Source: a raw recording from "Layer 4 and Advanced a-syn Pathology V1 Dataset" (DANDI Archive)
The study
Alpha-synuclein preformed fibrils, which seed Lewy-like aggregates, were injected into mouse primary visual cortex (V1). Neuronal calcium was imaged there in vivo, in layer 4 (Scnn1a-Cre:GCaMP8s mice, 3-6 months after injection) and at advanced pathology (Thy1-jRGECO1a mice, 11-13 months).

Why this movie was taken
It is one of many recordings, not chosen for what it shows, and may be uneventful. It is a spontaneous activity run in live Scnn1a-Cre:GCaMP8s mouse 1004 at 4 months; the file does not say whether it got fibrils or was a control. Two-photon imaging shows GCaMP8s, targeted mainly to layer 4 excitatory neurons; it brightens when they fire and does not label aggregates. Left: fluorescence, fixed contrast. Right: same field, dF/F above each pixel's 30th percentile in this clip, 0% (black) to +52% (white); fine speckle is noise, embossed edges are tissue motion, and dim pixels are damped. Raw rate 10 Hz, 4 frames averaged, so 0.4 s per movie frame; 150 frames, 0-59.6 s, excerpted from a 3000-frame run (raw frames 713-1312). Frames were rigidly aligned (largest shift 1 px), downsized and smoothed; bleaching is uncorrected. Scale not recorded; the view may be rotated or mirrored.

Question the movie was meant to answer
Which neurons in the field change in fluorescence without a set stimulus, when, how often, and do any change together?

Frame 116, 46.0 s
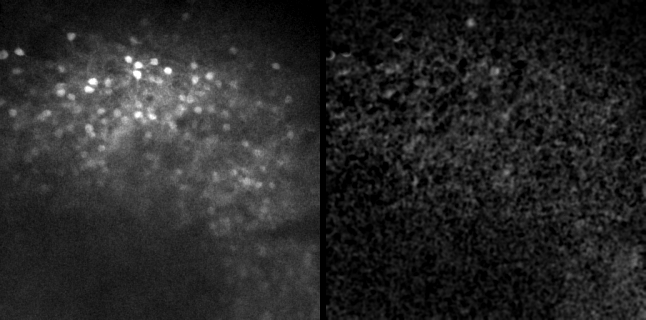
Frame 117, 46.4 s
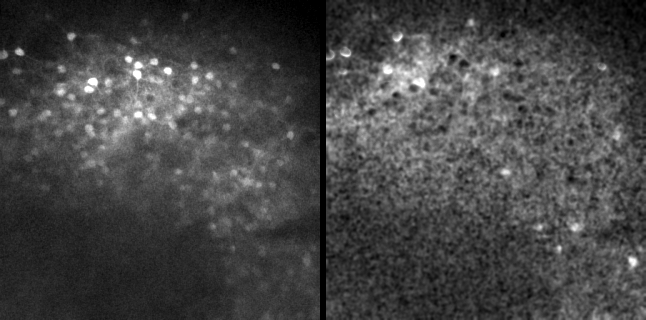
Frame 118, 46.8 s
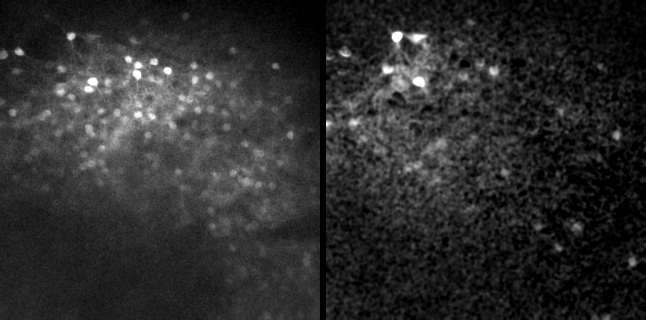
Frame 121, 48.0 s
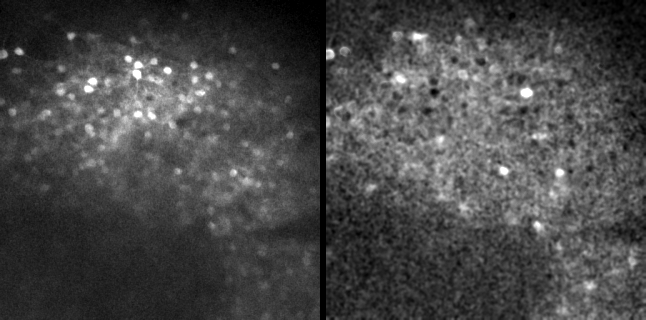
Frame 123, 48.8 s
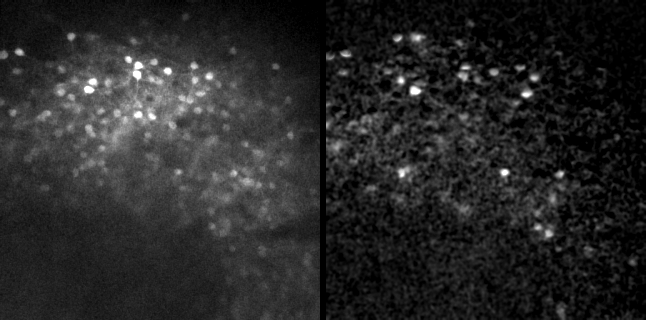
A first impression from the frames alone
Two distant layer 4 neurons repeatedly rise together. Seen: both are raised at 41.2 s, weakly at 43.6-44.0 s, strongly at 48.4-48.8 s and weakly again at 57.6 s. At 44.0 s they are almost the only compact signals in the field, so a large population event does not explain that pairing. The link is partial: the between-group neuron opened the 36.8-38.4 s episode with little from its partner, and the partner fired strongly at 55.2-56.4 s largely without it. Inference: they may share a thalamic or recurrent input that each can also do without. The quiet-time co-activations are more telling than those inside big episodes.

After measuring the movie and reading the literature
Two neurons overlap; a link is unproven
Two well-separated neurons in mouse visual cortex were bright at the same time on four occasions in one minute, but this is no more overlap than two such active cells could show by chance, and the clip is too short to prove or exclude a link.

First, what cannot be decided. Whether these two cells share an input was not measured, and the test that matters, coincidence over all 3000 frames at 10 Hz, cannot be run on this 600-frame excerpt averaged to 0.4 s. The tests available came out against a link but are weak: adding one to six shared events to a shifted trace was detected only 9-37% of the time.

What is seen: the lower-flank cell (A) and the between-group cell (B), 102 px apart, are both raised on 4 of 4 listed occasions, each above 5 SD. 'Rise together' is narrower: at most 3 of A's 6 rises have a B rise in the same frame or one before, and an onset detector found 1-2 of 6. At 57.6 s A is decaying while B rises. A also fired alone at 34.4-34.8 s. A cell at (102,161), lying between them, peaks as high as A, though for fewer frames.

The overlap is ordinary. Each cell exceeds 5 SD in 27 frames and 7 are shared; shifts give 4.6 (p=0.37), and within the active second half 10.7 (p=0.95). No overlap count passed across radii, neuropil weights and thresholds. Correlation is 0.31 (p=0.17) and about -0.09 after removing population activity, motion and trend. Against this reading, uncorrected traces correlate at 0.42-0.50 (p 0.01-0.06); since the surrounding rings correlate at 0.91, shared neuropil is the likely reason. The pair is also in the top 1.6% by co-elevation count, but was chosen for that.

The 48 s pairing belongs to a population event with 24-25 active cells. The quiet pairing at 43.6-44.0 s does not; there B had been raised since 36.8 s, so a rise of A had a good chance of meeting it. One residue, B leading A by a frame, weakens from r=0.25 to 0.075 (p=0.22) without that event.

Projection is not an issue for a single plane, and motion does not create these spots. Averaging to 0.4 s and GCaMP decay do lengthen overlaps and hide order, and the excerpt happens to hold both cells' active period; both can inflate apparent pairing.

The pair could not be found in two same-mouse runs. Overlaps of this kind occur in 4 of 4 other movies opened. The record is silent and its paper was not found. The nearest opened paper, PMC8376248, describes spontaneous ensembles against circular-shift surrogates; nothing new remains beyond one undecided pair. I claim nothing about layer 4 or fibril effects generally.

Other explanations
1. Shared recruitment into a population event: 24-25 active cells exceed 5 SD at f122-123, so it fits 1 of the 4 co-elevations well; 12 do at f104 and only 3 at f110-111, so it fits the quiet case poorly. Included in the best explanation.
2. A specific shared thalamic or recurrent input: not measured. No excess over shifts, and little left after population removal, but power is 9-37% for 1-6 shared events, so it is not excluded. About 18%, including weak links.
3. B leads A by about 0.4 s: depends on the population event. About 4%.
4. Motion, scan-line or neuropil artefact as the sole cause of the spots: same image row, but soma-shaped, survive ring subtraction, shifts under 0.5 px. About 3%. 
5. Fibril pathology: untestable, injection status not stored.

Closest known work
Nearest, opened: PMC8376248 (passages). Spontaneous coactive ensembles in mouse visual cortex; pairs count as connected only above 95% of circular-shift surrogates. Same: visual cortex, spontaneous activity, two-photon calcium, same kind of null. Differs: layer 2/3, weeks of tracking. Our pair does not pass an analogous test here. Nothing is left as new beyond one untested layer 4 pair.
PMC8643497 (opened, passages): pair correlations after striatal fibril seeding; no group difference in stationary epochs, raised during whisking. Same: fibril model, circularly shifted controls. Differs: S1 layer 2/3, 9 months, groups known.
PMC4338011 (abstract only): spontaneous pair correlations in mouse V1, higher under anaesthesia.
PMC4725109 (abstract only): factors determining pair correlations in V1 of anaesthetised cats.

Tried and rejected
Onset coincidence at three thresholds: 2, 1, 1; p=0.15, 0.46, 0.29. Lagged rises with three decay settings: lag-one r 0.25-0.28, shift p 0.0, 0.07, 0.03; 8-11% of distant pairs as large; lost without the population event. Cell matching to two same-mouse runs failed. Control pairs gave mixed results: two of four were detected at p=0.007, two were not (p=0.059, 0.54), the latter chosen by eye from a busy frame. Distant pairs with partial r up to 0.91 exist but were not validated and are not claimed.

